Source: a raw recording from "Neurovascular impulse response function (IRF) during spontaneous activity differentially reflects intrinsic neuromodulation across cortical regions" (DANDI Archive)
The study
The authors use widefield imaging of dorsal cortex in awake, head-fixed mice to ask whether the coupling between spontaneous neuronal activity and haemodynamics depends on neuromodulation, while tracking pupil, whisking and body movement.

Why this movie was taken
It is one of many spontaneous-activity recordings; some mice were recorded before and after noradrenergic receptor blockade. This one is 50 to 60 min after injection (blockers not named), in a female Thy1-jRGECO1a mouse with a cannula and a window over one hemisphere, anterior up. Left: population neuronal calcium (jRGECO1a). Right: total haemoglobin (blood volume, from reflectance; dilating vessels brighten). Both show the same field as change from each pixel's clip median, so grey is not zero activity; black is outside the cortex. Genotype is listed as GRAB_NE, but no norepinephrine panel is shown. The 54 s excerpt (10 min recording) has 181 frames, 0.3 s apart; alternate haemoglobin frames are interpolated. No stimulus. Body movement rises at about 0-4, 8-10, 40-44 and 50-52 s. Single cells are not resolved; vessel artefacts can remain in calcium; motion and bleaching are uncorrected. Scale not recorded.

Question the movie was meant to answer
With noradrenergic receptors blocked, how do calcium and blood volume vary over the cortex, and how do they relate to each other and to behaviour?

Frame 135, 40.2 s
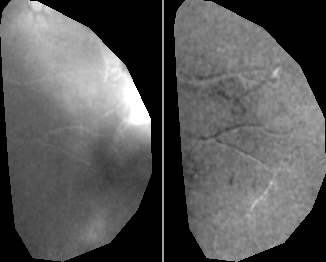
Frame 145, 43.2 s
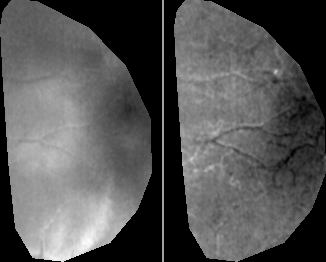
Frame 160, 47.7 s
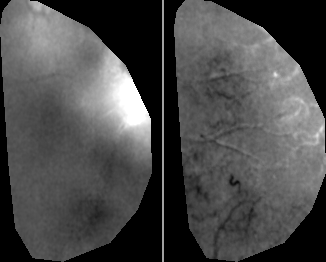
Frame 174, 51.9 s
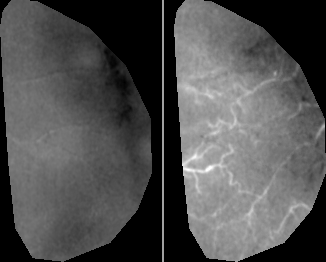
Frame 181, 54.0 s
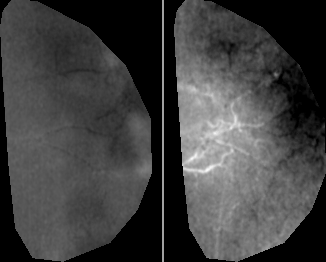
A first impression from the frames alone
Lateral neurons go silent as medial and central neurons take over around movement. Seen: lateral calcium collapsed by 41.1 s and again around 50 to 53 s, while central-medial calcium rose. The 40.2 s lateral surge ended just as listed movement began, and lateral bursts resumed by 46 s after the bout. Low lateral calcium also accompanied medial recruitment near 3 s and low anterolateral calcium near 10 s. Inference: movement or arousal may end an internally generated lateral rhythm, or two networks may compete. With blockers on board this switch may not need noradrenaline, but blockade is unconfirmed.

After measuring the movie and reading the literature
Movement quiets lateral cortex's resting bursts after blockade
In recordings from mice given noradrenaline-receptor blockers, bursts of activity at the side of the cortex usually thin out when the mouse moves, while the middle of the cortex becomes active; this resembles the known switch from a quiet to an active state, and equally deep lateral lows also occur without movement.

What could not be tested comes first. There is no vehicle run, no proof of blockade, no baseline rest period, and movement is timed only to 2 s. Each movie is a 54 s excerpt.

At rest this mouse's lateral cortex bursts to 10-14% above its clip median. In four of four movement bouts a medial-central patch, probably limb and trunk cortex, rises to 7-9%, and lateral cortex then shows no value above 0.7% for 2.1 s. Only three of four bouts were preceded by a clear lateral burst. Against rest windows that also follow a lateral burst, all four fall at or below the 6th percentile for lateral mean and maximum, although 16% of those rest windows are burst-free too.

'Silent' is too strong. During the medial peak lateral calcium is flat and moderately low (-2.0, SD 1.6). Its floor, near -7, comes 2-4 s after medial onset, and the same floor occurs at rest. Competition is unresolved: raw correlation is -0.17 and 0.04 at rest; it becomes -0.79 after global-signal removal, a step that itself creates negative correlations.

Processing matters. Subtracting the clip median hides absolute activity, so a burst-free trace looks 'low'; 3.3 Hz sampling can alias bursts; and a favourable excerpt could exaggerate the pattern. None easily explains reduced variance. Lateral calcium leads blood volume, lows survive regression on it, and frame-to-frame change falls in movement. Motion was not measured directly.

The mean map repeats in three of three other blockade movies, including two more mice. None is significant alone for lateral mean (p 0.09-0.20); jointly they reach p = 0.039, and 0.0025 for burst fraction, with ROIs placed by eye. None of their five events stands out individually, and Thy1_307 lateral cortex was already low before movement, then surged. In two of two unblocked movies lateral calcium rose with movement, but these are poor controls.

The likeliest account is known. Shahsavarani et al., with the same indicator, report strong lateral fluctuations at rest, anterior lateral variance dropping at locomotion, and hindpaw cortex activating. What remains is the same kind of switch in recordings labelled noradrenergic blockade, with a lower lateral mean. Arousal is inferred, and independence from noradrenaline is untested.

The source abstract does not report this; the paper was not found. A decisive test would align full 10 Hz runs to accelerometer onsets before injection, after vehicle and after blockers, matched on prior lateral bursts, with mouth video.

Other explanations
1. Lateral lows just follow any burst. For: rest lows of -7.4 (main) and -7.0 to -8.2 (same mouse later) equal post-movement lows; 16% of burst-matched rest windows are also burst-free. Against: all four main bouts lie at or below the 6th percentile of those windows for mean and maximum. About 0.5 for the deep post-movement lows, 0.1-0.15 for the whole effect.
2. Active competition between medial and lateral networks. For: opposite-sign maps; after removing the global signal, lateral-medial r = -0.79 (-0.66 at rest, -0.88 in movement), and -0.70, -0.74, -0.45 in the other blockade movies. Against: global regression forces negative correlations; unadjusted r = -0.17, 0.04 at rest, and -0.06, 0.20, 0.36 in the others. Unresolved; about 0.1.
3. Haemodynamic or motion artefact. Against: calcium leads blood volume, lows survive regression, frame-to-frame change falls; motion not measured directly. About 0.05.
4. Unrecorded mouth movement drives the resting bursts and stops in body movement. Whisking was at its median in most bursting periods; mouth not recorded. About 0.1.

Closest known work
PMC10592480 (Shahsavarani et al. 2023), opened, passages and Figure 5 legend. Same: Thy1-jRGECO1a widefield; strongly varying anterior lateral frontal and lateral somatosensory activity at rest; anterior lateral frontal variance drops with locomotion while hindpaw cortex rises; resting fluctuations grow as arousal falls. Different: no blockade in the passages read; variance rather than trial mean falls; locomotion rather than brief movements; anterior lateral frontal focus, whereas here the clearest loss is lateral and the anterolateral margin is weaker. Left as new: the pattern in recordings labelled noradrenergic blockade, and a lower lateral mean.
PMC10120783, opened, passages. Same: activity below rest after motorised stopping, largest in peripheral nodes. Different: Thy1-GCaMP6f, treadmill, no blockade in the passages read; spontaneous stopping keeps its increases.
Poulet & Petersen 2008 and Crochet & Petersen 2006 (barrel cortex slow fluctuations damped by whisking): not opened, cited within PMC10592480.
PMC10238096 (neuromodulatory axons follow movement state): not opened, abstract opening only.

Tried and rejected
Bin-wise test: lateral p = 0.086, medial p = 0.0003. Single-movie shift tests: lateral SD p = 0.006, 0.31, 0.13, 0.000; burst fraction p = 0.017, 0.22, 0.13, 0.000 (main, same mouse later, Thy1_301, Thy1_307). Dropping bins 0 and 40 s, where timing is ambiguous, gives lateral mean p = 0.023; a wider lateral strip gives p = 0.064 (mean), 0.000 (SD). Rejected: 'silent', lows unique to movement, continuous raw anticorrelation. Global-signal regression gave strong anticorrelation but is biased that way. Joint p values came after seeing the maps, with ROIs placed by eye, so they are optimistic. Vessel registration failed (SD 16 px, mismatches). No rhythm frequency is claimed, since 3.3 Hz sampling can alias. Searches 17 and 24 on blockade and waking state gave no direct match.

